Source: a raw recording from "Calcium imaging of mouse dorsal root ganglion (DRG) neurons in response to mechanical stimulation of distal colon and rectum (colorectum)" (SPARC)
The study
The collection was made to characterise the chemosensitivity of colorectal afferents to acidic hypertonic solution and inflammatory soup, and to map these neurons across thoracolumbar and lumbosacral DRG. Mechanical stimuli (distension, mucosal shear) were applied first.

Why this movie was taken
It is one recording of many, not chosen for what it shows. It films a live ex vivo T12 ganglion still connected to the colorectum (mouse 20200321, male, 23 weeks, zymosan group). VGLUT2 sensory neurons express GCaMP6f (brighter when calcium rises); widefield. The stimulus, read from the file name, is fluid flow along the colorectal lining (mucosal shear); onset times are not recorded. Only a small share of a ganglion's neurons serve the colon. Top panel: fluorescence as deposited, reduced in size. Bottom panel: same field, aligned, each spot's rise over baseline relative to its surroundings (black none, white 4%), lightly smoothed; it hides whole-field changes, and focus shifts, movement or debris can light it up. Rings or crescents there during tissue shifts are probably dust. 175 frames, 0 to 34.8 s, one in 12 of 2100 kept, so brief events can be missed. Scale not recorded; the record's pixel size and frame rate do not fit this file.

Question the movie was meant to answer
Do any neurons in this ganglion change calcium during the recording with mucosal shear, and if so, which and when?

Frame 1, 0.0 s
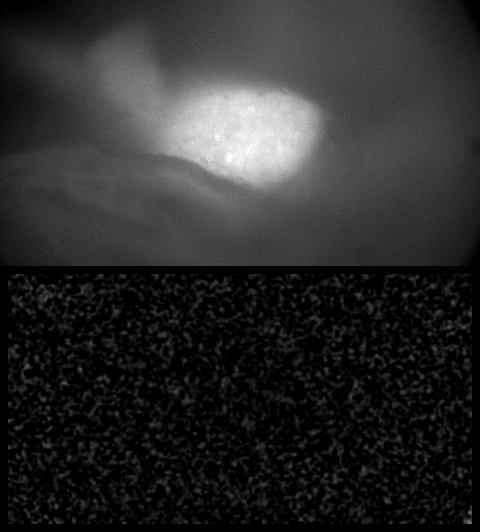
The T12 ganglion packs together the cell bodies of spinal sensory neurons, each sending one axon branch to the periphery and another to the spinal cord. Here the ganglion is the bright, compact oval, glowing because its VGLUT2 neurons, most of the sensory population, carry GCaMP6f. The dimmer, blurred band joining it is probably root or nerve, out of focus, and the fold along its lower edge is probably neighbouring connective or spinal tissue.

A few colonic neurons among these should have endings in the gut wall. Flow over the lining would deform those endings, open mechanically gated channels and, if threshold is reached, send spikes past the cell body, where voltage-gated channels admit calcium. In other DRG recordings, GCaMP6f reports this as a quick rise and a slower decay confined to one soma. Zymosan treatment in other work makes the colorectum hypersensitive to distension (PMC3477568), though this one animal cannot test that.

At the start the ganglion looks quiet: the rise map shows only fine-grained speckle, with no soma-sized spot standing clear of it. Three cell bodies are brighter in raw fluorescence, the largest near the lower edge, one mid-ganglion and one in the upper half. That may reflect more indicator, higher resting calcium or better focus, and is not evidence of firing.

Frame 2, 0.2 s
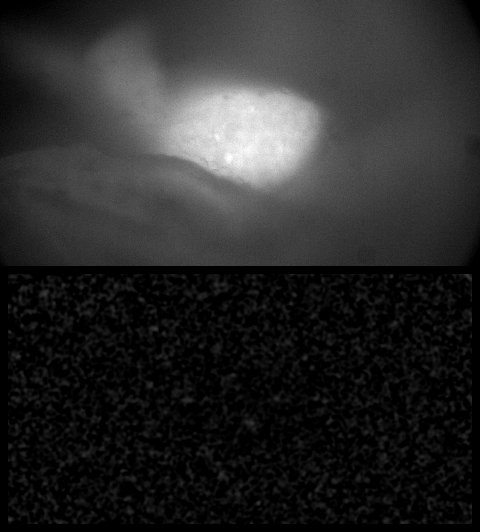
The ganglion's neurons show no strong firing over this fifth of a second, and the brightest somata keep their steady glow. One very faint smudge lies in the lower-middle ganglion, just tipward of the largest bright soma. Averaged raw fluorescence puts it about half a percent above its surroundings, close to the noise. It could be the tail of a small calcium load from before the recording began, but it is too weak here to call a response.

In other neurons GCaMP6f begins to rise within tens of milliseconds of spiking, so a strong burst in this interval could already have begun to show. Single spikes were resolved in a similar ganglion preparation filmed at 100 frames per second (PMC6513768), but here out-of-focus glow from neighbouring cells and sparse sampling could hide one. Since the onset of flow is unknown, this quiet may simply precede the stimulus and does not show that any cell is insensitive to shear.

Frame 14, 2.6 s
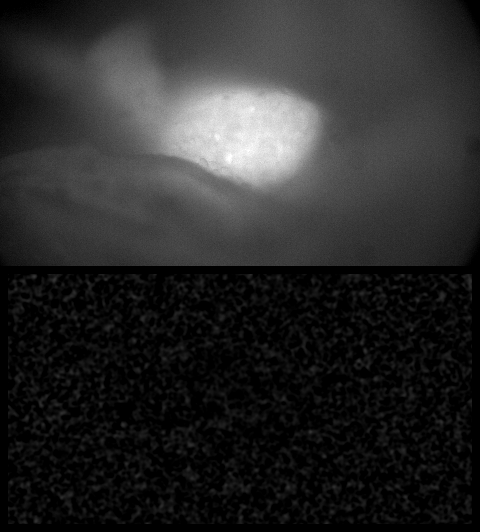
The neurons are close to resting calcium by 2.6 s, and no new soma-sized rise has appeared. The faint smudge just tipward of the largest bright soma does persist for a while: in averaged raw fluorescence it stays about 0.3-0.5% above its later level until about 1.5 s and is gone by 2 s. A soma clearing a small calcium load left from earlier firing would fade like this, on the one-to-two-second scale. The signal is close to the noise, though, and the whole field also dims slightly in the first few frames, so I hold it only as a hint.

The brightest somata show no lasting increase. The interval argues against strong firing that starts and stops among the resolved cells. Steady firing is harder to exclude, because a constant calcium level would be absorbed into the baseline. The tissue lies very still, so flow has probably not begun, although these frames alone cannot prove that.

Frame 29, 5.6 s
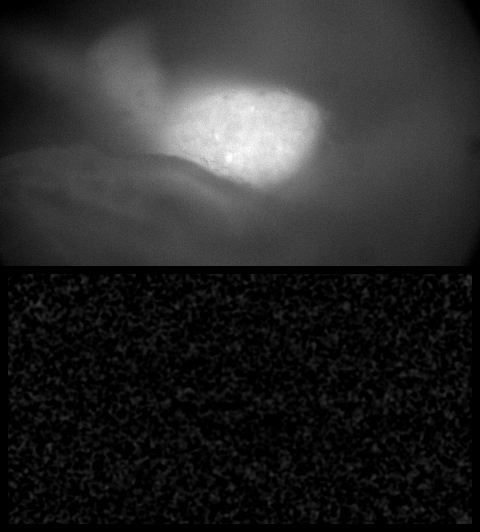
The T12 neurons stay at rest for another three seconds, while the tissue around them begins to stir. No soma-sized rise appears and persists within the ganglion, and the brightest cell bodies hold their steady glow. A faint patch at the ganglion's left side at 5.6 s is no stronger than the flicker beyond the tissue, so it does not count as calcium entry.

Until about 4.6 s the preparation is nearly motionless. The ganglion and the fold then shift together by about a fiftieth of a soma's width, and from about 5.2 s they begin to tremble. The attached colorectum could transmit such a tremor once fluid is pumped through it, so flow has probably just started, though the movie carries no direct record of it. A silent ganglion would still be plausible: in lumbosacral ganglia only about 3% of VGLUT2 neurons were colonic by tracing, and not all colorectal afferents responded to shear (PMC6513768). This focal plane may hold few shear-sensitive cells, or none.

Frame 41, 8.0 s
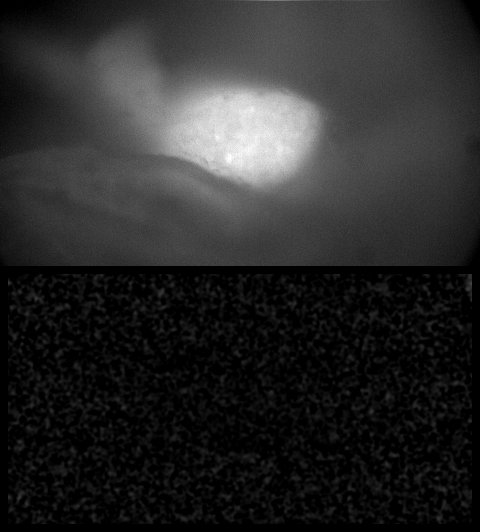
Within the body of the ganglion the T12 neurons show no convincing calcium response, although the preparation is now moving. The whole field jumps briefly at 5.8 s by about a twentieth of a soma's width and then keeps trembling, as a gut perfused by a pump might make it do. If this marks flow, mucosal endings are now being stimulated. Mucosal afferents are usually silent at rest and fire briefly when lightly stroked (PMC6288476).

The one candidate sits at the ganglion's tip, at the end opposite the presumed root or nerve. A small spot there brightens from about 6.4 s, peaks near 7.0 s at several percent over the local glow and is gone by about 7.6 s, without changing place. A few spikes in a small marginal neuron or process could do this. The spot is smaller than the resolved somata and lies on the steep brightness border, so tissue jitter or debris could also contribute. No cell body is resolved beneath it, and I leave it unassigned.

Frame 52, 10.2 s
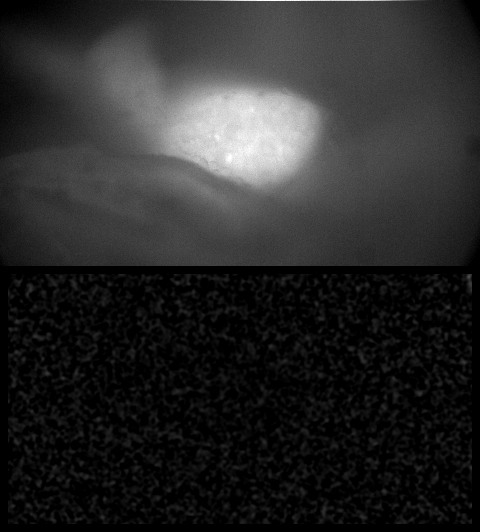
The T12 neurons remain at rest through 10.2 s, with no cell body gaining calcium above the speckle and the brightest somata keeping their steady glow. The spot at the ganglion's tip does not light up again, so that structure, if it was neural, is not firing in regularly repeated detectable bursts. Its identity stays open.

The tissue keeps trembling, less strongly than just after 5.8 s, and somatic detail shows no consistent change in sharpness between 8.0 and 10.2 s, so focus has stayed usable. If this tremor reports flow along the colorectum, several seconds of stimulation have not driven a detectable burst in any resolved neuron. That would fit a ganglion with few colonic cells, or mucosal endings that did not reach threshold. Weak firing, or responders lying deeper in the ganglion, would still escape this widefield view.

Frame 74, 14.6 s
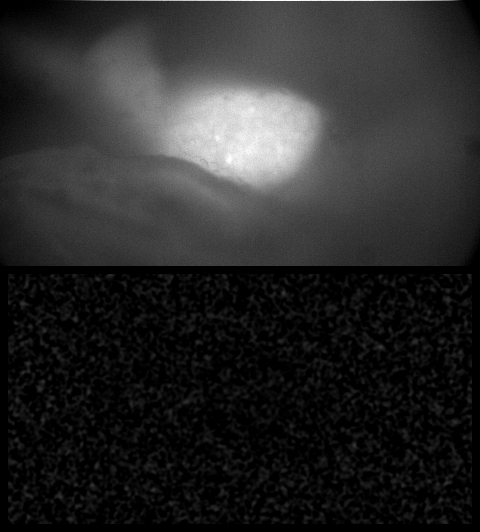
The T12 neurons stay at resting calcium through 14.6 s: no soma-sized rise persists, and the brightest cell bodies keep their steady glow. A faint patch inside the ganglion, toward the presumed root or nerve, is weakly raised from about 10.6 to 11.8 s. At about half a percent it barely exceeds the surrounding flicker, so I do not count it as a response. The spot at the ganglion's tip also stays dark.

The speckle is, if anything, finer and weaker over the bright ganglion than over dim tissue, so a strong burst in a focused soma should stand out. Small calcium rises could still be diluted by glow from neighbouring somata. The tissue keeps trembling around a nearly constant position. If that is the mechanical trace of flow, the colonic endings have now been swept for about nine seconds without a clear response in a resolved cell. That silence fits the small share of neurons expected to serve the colon.

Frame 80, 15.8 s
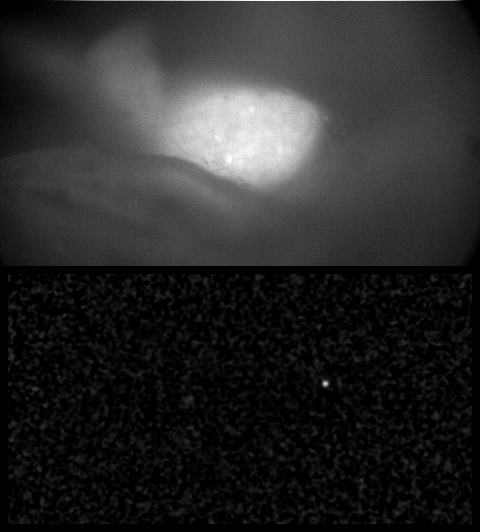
A small structure at the ganglion's tip brightens strongly, and one neuron toward the presumed root or nerve may be gaining a little calcium. The tip signal climbs from about 15.2 s and reaches roughly 9% over the local glow by 15.8 s, at the same place that lit near 7.0 s. The same place also brightens, without moving, in two other recordings of this ganglion, one with distension and one with shear. A drifting particle would not return to one spot like that, so a small marginal neuron or process anchored in the tissue is more likely. It is well under half as wide as the responding soma-sized spots seen elsewhere, and a fixed feature moving through focus is not excluded.

The root-side patch rises at about 14.8 s to 0.6-0.8% and is still present at 15.8 s. It lies where the 11 s flicker was, which fits weak or sparse firing or a deeper soma, but it is only just above the noise. The other resolved neurons stay quiet. The tissue is still trembling, so both signals probably fall within flow, though timing alone does not prove that flow drives them.

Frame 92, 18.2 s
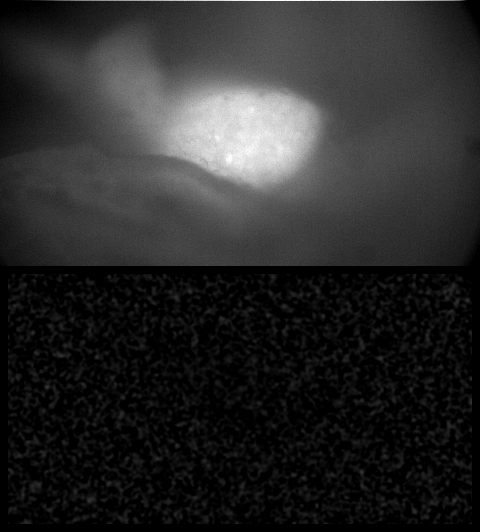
The structure at the ganglion's tip completes a brief transient, and the ganglion is back near resting calcium by 18.2 s. The tip signal peaks at about 16.0-16.2 s, falls through 16.6 s and is gone by about 17.2 s, staying in place throughout. A short burst in a small cell or process could load calcium and clear it this quickly, since a small volume empties fast. The rise and fall are almost equally quick, whereas a soma usually clears calcium more slowly than it loads it, so a fixed structure passing through focus remains possible. The tip site is hard to see at rest, which fits little indicator or a position out of focus.

The weak patch toward the presumed root or nerve fades after about 16.4 s, leaving roughly a second and a half of signal near the noise. A few spikes in a deeper soma could do this. The other resolved neurons stay at rest, although the continuing tremor suggests that flow is still on.

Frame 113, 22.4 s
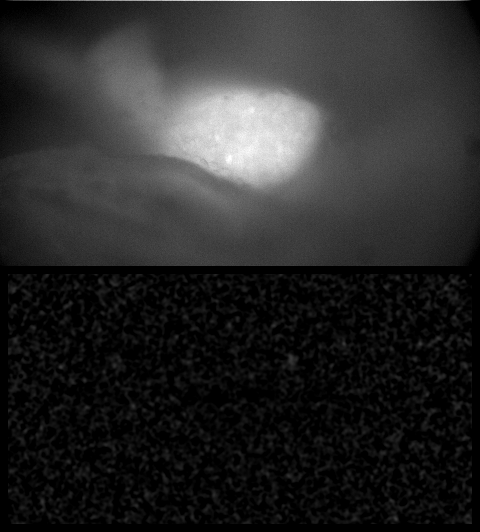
One neuron at the ganglion's upper border, near the tip, probably holds raised calcium, the most persistent candidate so far. A compact, roughly soma-sized rise begins at about 18.2-18.4 s, reaches 1% by 18.8 s and then creeps up to about 1.4% by 21-22 s. Low-rate sustained firing could do this, with new calcium entry offsetting clearance, whereas a single brief burst would have peaked early and decayed by now.

No soma brightens obviously to the eye in raw fluorescence, but averaging frames reveals a single round spot there, not a band along the border as a shift of this steep edge would give. Average position and sharpness barely change. The same place also brightens for about six seconds in another shear recording of this ganglion. These points favour a real cell, although a local tilt is not excluded at so small a rise. The tissue is still trembling, so the response probably falls within flow, and it could be a slowly adapting or late-recruited afferent. The other resolved neurons stay at rest.

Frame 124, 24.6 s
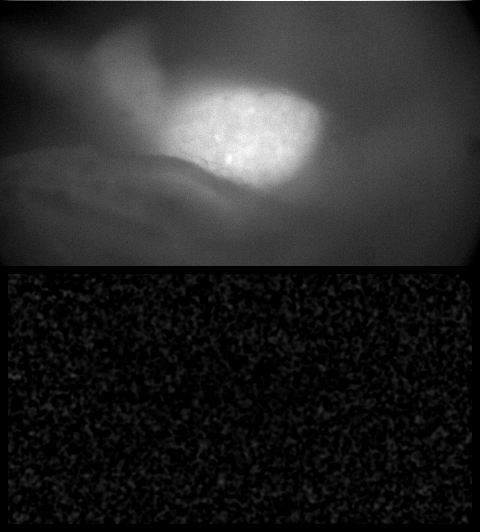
The probable responder at the ganglion's upper border, near the tip, returns to baseline. Its rise holds at 1.1-1.4% until 23.6 s, halves by about 24.0 s and is essentially gone by 24.4 s, about six seconds after it began. If this is a neuron, its low-rate firing stopped, and calcium pumps and mitochondrial uptake cleared a small load within about a second, which is plausible for so modest a rise.

The quick onset, sustained plateau and quick loss resemble firing that switches on and off more than a slow drift of focus. Fine detail at the upper border does soften by a few percent over the same interval, so a small local tilt cannot be ruled out. The tremor of the tissue continues past the end of the response. If the tremor reports flow, the cell fell silent while flow was still on, as an adapting afferent would. The other resolved neurons stay at rest, and shear is a possible cause, not a demonstrated one.

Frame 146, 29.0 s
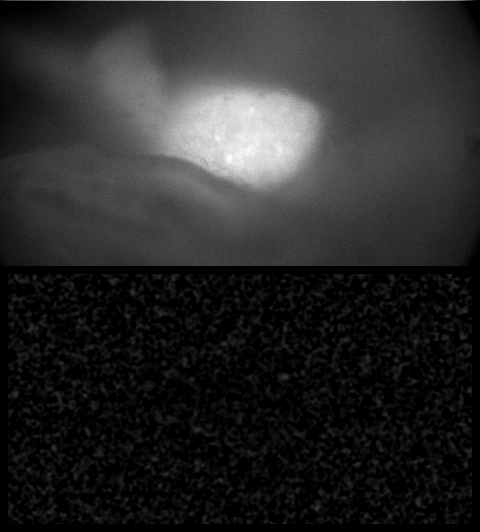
A neuron in the upper half of the ganglion, toward the tip, probably undergoes a brief calcium transient. A compact rise starts at about 28.2-28.4 s, peaks near 1.6% at 28.6-28.8 s and is already declining at 29.0 s. Climbing over about half a second, it would fit a short burst in one soma. It lies about two soma widths from the earlier upper-border candidate, so it is probably a different cell. Averaged raw fluorescence shows a single round spot inside the ganglion, although no soma brightens obviously to the eye.

Just before this, the mechanics change. The tremor that began near 5.2 s stops at about 27.2 s, and the ganglion settles into a slightly different position. The other shear recording of this ganglion trembles over nearly the same period, so this probably marks flow ending after about 22 s. The transient then follows the stop by about a second. It could be an off-response, spontaneous firing or an effect of resettling tissue. The other neurons stay near rest.

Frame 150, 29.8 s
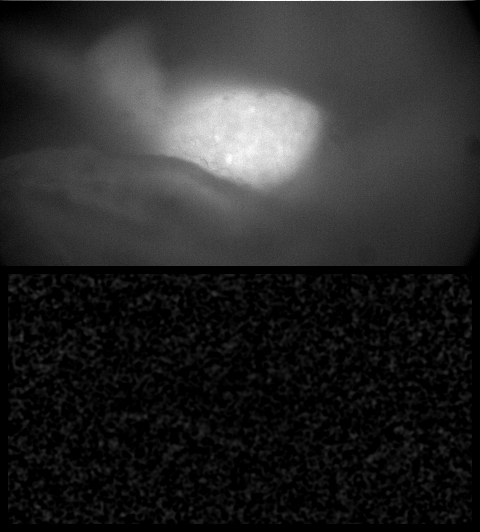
The neuron that brightened in the upper half of the ganglion clears its calcium. In averaged raw fluorescence its rise falls from about 1.3% at 29.0 s to 0.8% at 29.4 s and about 0.6% at 29.6-29.8 s, although by then the rise map no longer separates it from speckle. Having climbed in about half a second, it takes longer to fade, and this fast rise and slower fall is the shape expected when a short burst loads a soma and pumps then empty it. The amplitude is small, so chance and focus are not fully excluded, but sharpness changes little over these frames.

The other resolved neurons stay near resting calcium. Faint flecks come and go in the dim tissue beyond the ganglion too, so they say nothing about neuronal firing. The tissue lies still, so flow has probably ended and this decay is unlikely to reflect movement. One brief event outside the probable flow period does not establish a shear response.

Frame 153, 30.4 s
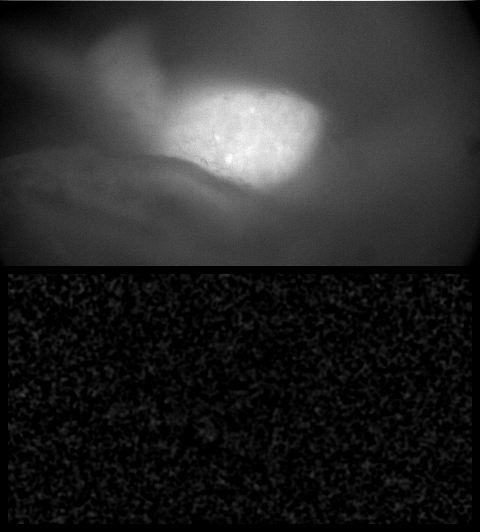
The T12 neurons show no new clear calcium response over this 0.6 s. The cell in the upper half of the ganglion probably finishes clearing its small calcium load, its averaged raw signal sinking from about 0.6% to 0.2-0.3% by 30.4 s. A weak, diffuse patch also appears at the ganglion's lower border, toward the presumed root or nerve. It is barely suggested at 29.8 s and slightly more distinct by 30.2-30.4 s.

A soma starting to fire could brighten this gradually, but the patch has no compact, cell-shaped outline, and its strongest point wanders from frame to frame. It lies over the thin, dark, crooked line at the tissue edge, perhaps a capsule fold or fine vessel, and a similarly faint patch appears in the dim tissue along the fold. Chance flicker or slight movement of that edge explains it better than calcium entry. The brightest somata show no local rise, and no shear response is established.

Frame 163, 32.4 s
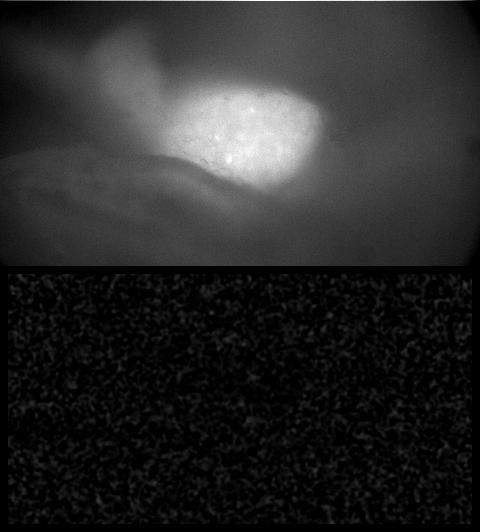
One neuron just tipward of the largest bright soma may be starting to gain calcium, so weakly that single frames do not show it. In averaged raw fluorescence its position climbs from about baseline at 30.2 s to 0.3-0.4% at 31.4-31.8 s and about half a percent by 32.4 s, still near the noise. It is the place that was faintly raised in the first second and a half, which fits a cell with occasional low-rate firing.

The weak patch at the ganglion's lower border does not develop into a responding cell. It has faded by about 31 s, a fleck close by at 31.4 s is gone by 31.8 s, and neither is stronger than the flicker in dim tissue. Between 31.8 and 32.2 s the ganglion and the dim field darken together by about half a percent. A change common to all tissue points to lighting or focus, not to neurons falling silent. The other candidates stay dark, and the tissue remains free of the earlier tremor.

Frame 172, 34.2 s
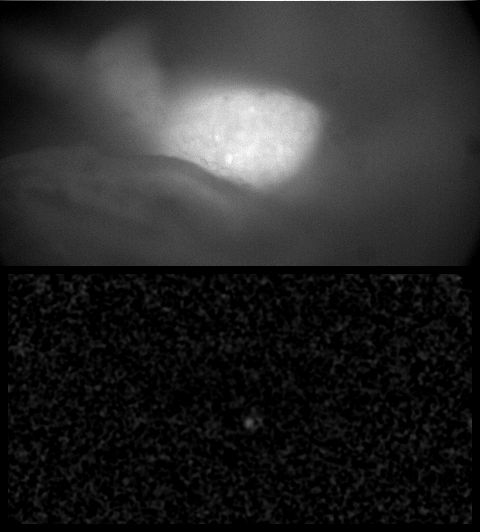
One neuron in the lower-middle part of the ganglion, just tipward of the largest bright soma, is probably gaining calcium. In averaged raw fluorescence its position climbs steadily from about half a percent at 32.4 s to 0.8% at 33.0 s and 1.3% by 34.2 s, when the map shows a compact, roughly soma-sized spot. Low-rate spiking could produce this slow climb, with each spike's calcium entry adding to what has not yet been cleared. A single strong burst would have risen faster.

This cell lies well inside the ganglion, where brightness varies gently and the small movements seen here could mimic only a minor rise. No soma brightens obviously to the eye, but averaging reveals one round spot about as wide as the earlier upper-border one. A local focus change is not excluded. The other neurons stay at rest. The tremor that probably marked flow ended about seven seconds ago, so this is a probable calcium rise, perhaps spontaneous or delayed, and not evidence of shear sensitivity.

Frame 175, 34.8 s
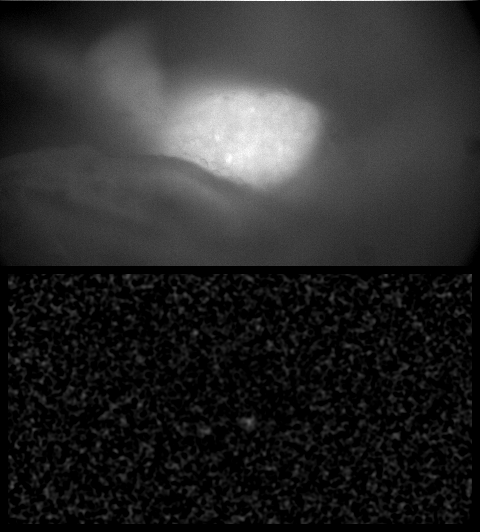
The neuron just tipward of the largest bright soma keeps its raised calcium to the end of the recording. Its compact spot holds the same place from 34.2 to 34.8 s at about 1.5%, with no clear further trend, though so few frames cannot tell a plateau from a slowing climb. Either would fit low-rate spiking, and the movie ends before a decay could separate a calcium transient from a slow focus change. A fainter patch at the lower border, toward the presumed root or nerve, appears only at 34.8 s, when speckle strengthens across the whole field, so I do not count it.

Across the recording, then, three soma-sized sites probably gain a little calcium: the upper border at about 18.3-24.3 s, the upper half at 28.3-30.3 s, and this cell from about 31 s. A smaller structure at the tip flashes near 7.0 and 16.0 s. If the tremor at 5.2-27.2 s marks flow, only the upper-border cell and the tip structure brighten during it. Without logged flow times, shear remains a possible cause, not a shown one.

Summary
The T12 ganglion holds the cell bodies of spinal sensory neurons, a small share of them colonic. Flow over the gut lining should deform their endings and, if they spike, let calcium into the soma, where GCaMP6f reports it. For most of the 34.8 s, most resolved VGLUT2 neurons stayed near resting calcium, and the brightest somata kept a steady glow.

The preparation lay still until about 4.6 s, trembled from about 5.2 to 27.2 s, then lay still again. The other shear recording of this ganglion trembles over nearly the same period, so this probably marks flow. Within it, a small structure at the ganglion's tip brightened near 7.0 s and, by about 9%, near 16.0 s, always in one place. A soma-sized spot at the upper border held 1-1.4% from about 18.3 to 24.3 s. After it, a spot in the upper half rose to about 1.6% at 28.7 s and faded by about 30.4 s, and a cell just tipward of the largest bright soma climbed from about 31 s to 1.5% at the end. A root-side patch (about 14.8-16.4 s) barely exceeded noise.

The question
The movie answers this partly. Probably yes: three soma-sized sites change calcium a little (upper border, 18.3-24.3 s; upper half, 28.3-30.3 s; lower-middle, from about 31 s, after a faint raised level in the first 1.5 s). A fourth, smaller site at the tip flashes near 7.0 and 16.0 s. All soma-sized rises are under 2%, weaker than the 3% within 200 ms used to detect transients in a similar preparation (PMC6513768), so local focus change is not excluded for any. Whether shear caused them is not settled. If the tremor marks flow, only the upper-border cell and tip structure are candidates. Both sites also brighten in the second shear recording, which supports the upper-border cell most. The tip site brightens during distension too, so it is not specific to shear. The two late cells rose after the tremor ended. Weak, brief or deep responses could be missed, so quiet cells cannot be called shear-insensitive.

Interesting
1. The tip structure returns to the same place in three recordings of this ganglion, which argues against drifting debris. It could be a small marginal neuron, a process, or a fixed feature moving through focus. I am fairly confident that it is fixed, but unsure that it is neural. A focal stack and a calcium-insensitive co-expressed fluorophore would test it.

2. The upper-border cell began some 13 s after the probable start of flow and fell silent before its end. It could be a late-recruited or adapting afferent, or local tilt at a steep edge. Confidence is moderate that it is a cell and low that it serves the colon. Repeated recordings with logged flow and retrograde colonic label would test it.

3. The ganglion showed little activity although the animal belongs to the zymosan group. Any sensitisation may lower thresholds without raising ongoing firing, or affect few cells here. I am fairly sure no strong burst occurred among resolved somata in the kept frames, but unsure of the meaning: steady firing joins the baseline, and treatment within the group is unspecified. Stimulus-free recordings from zymosan and control animals, with electrophysiology, would test it.

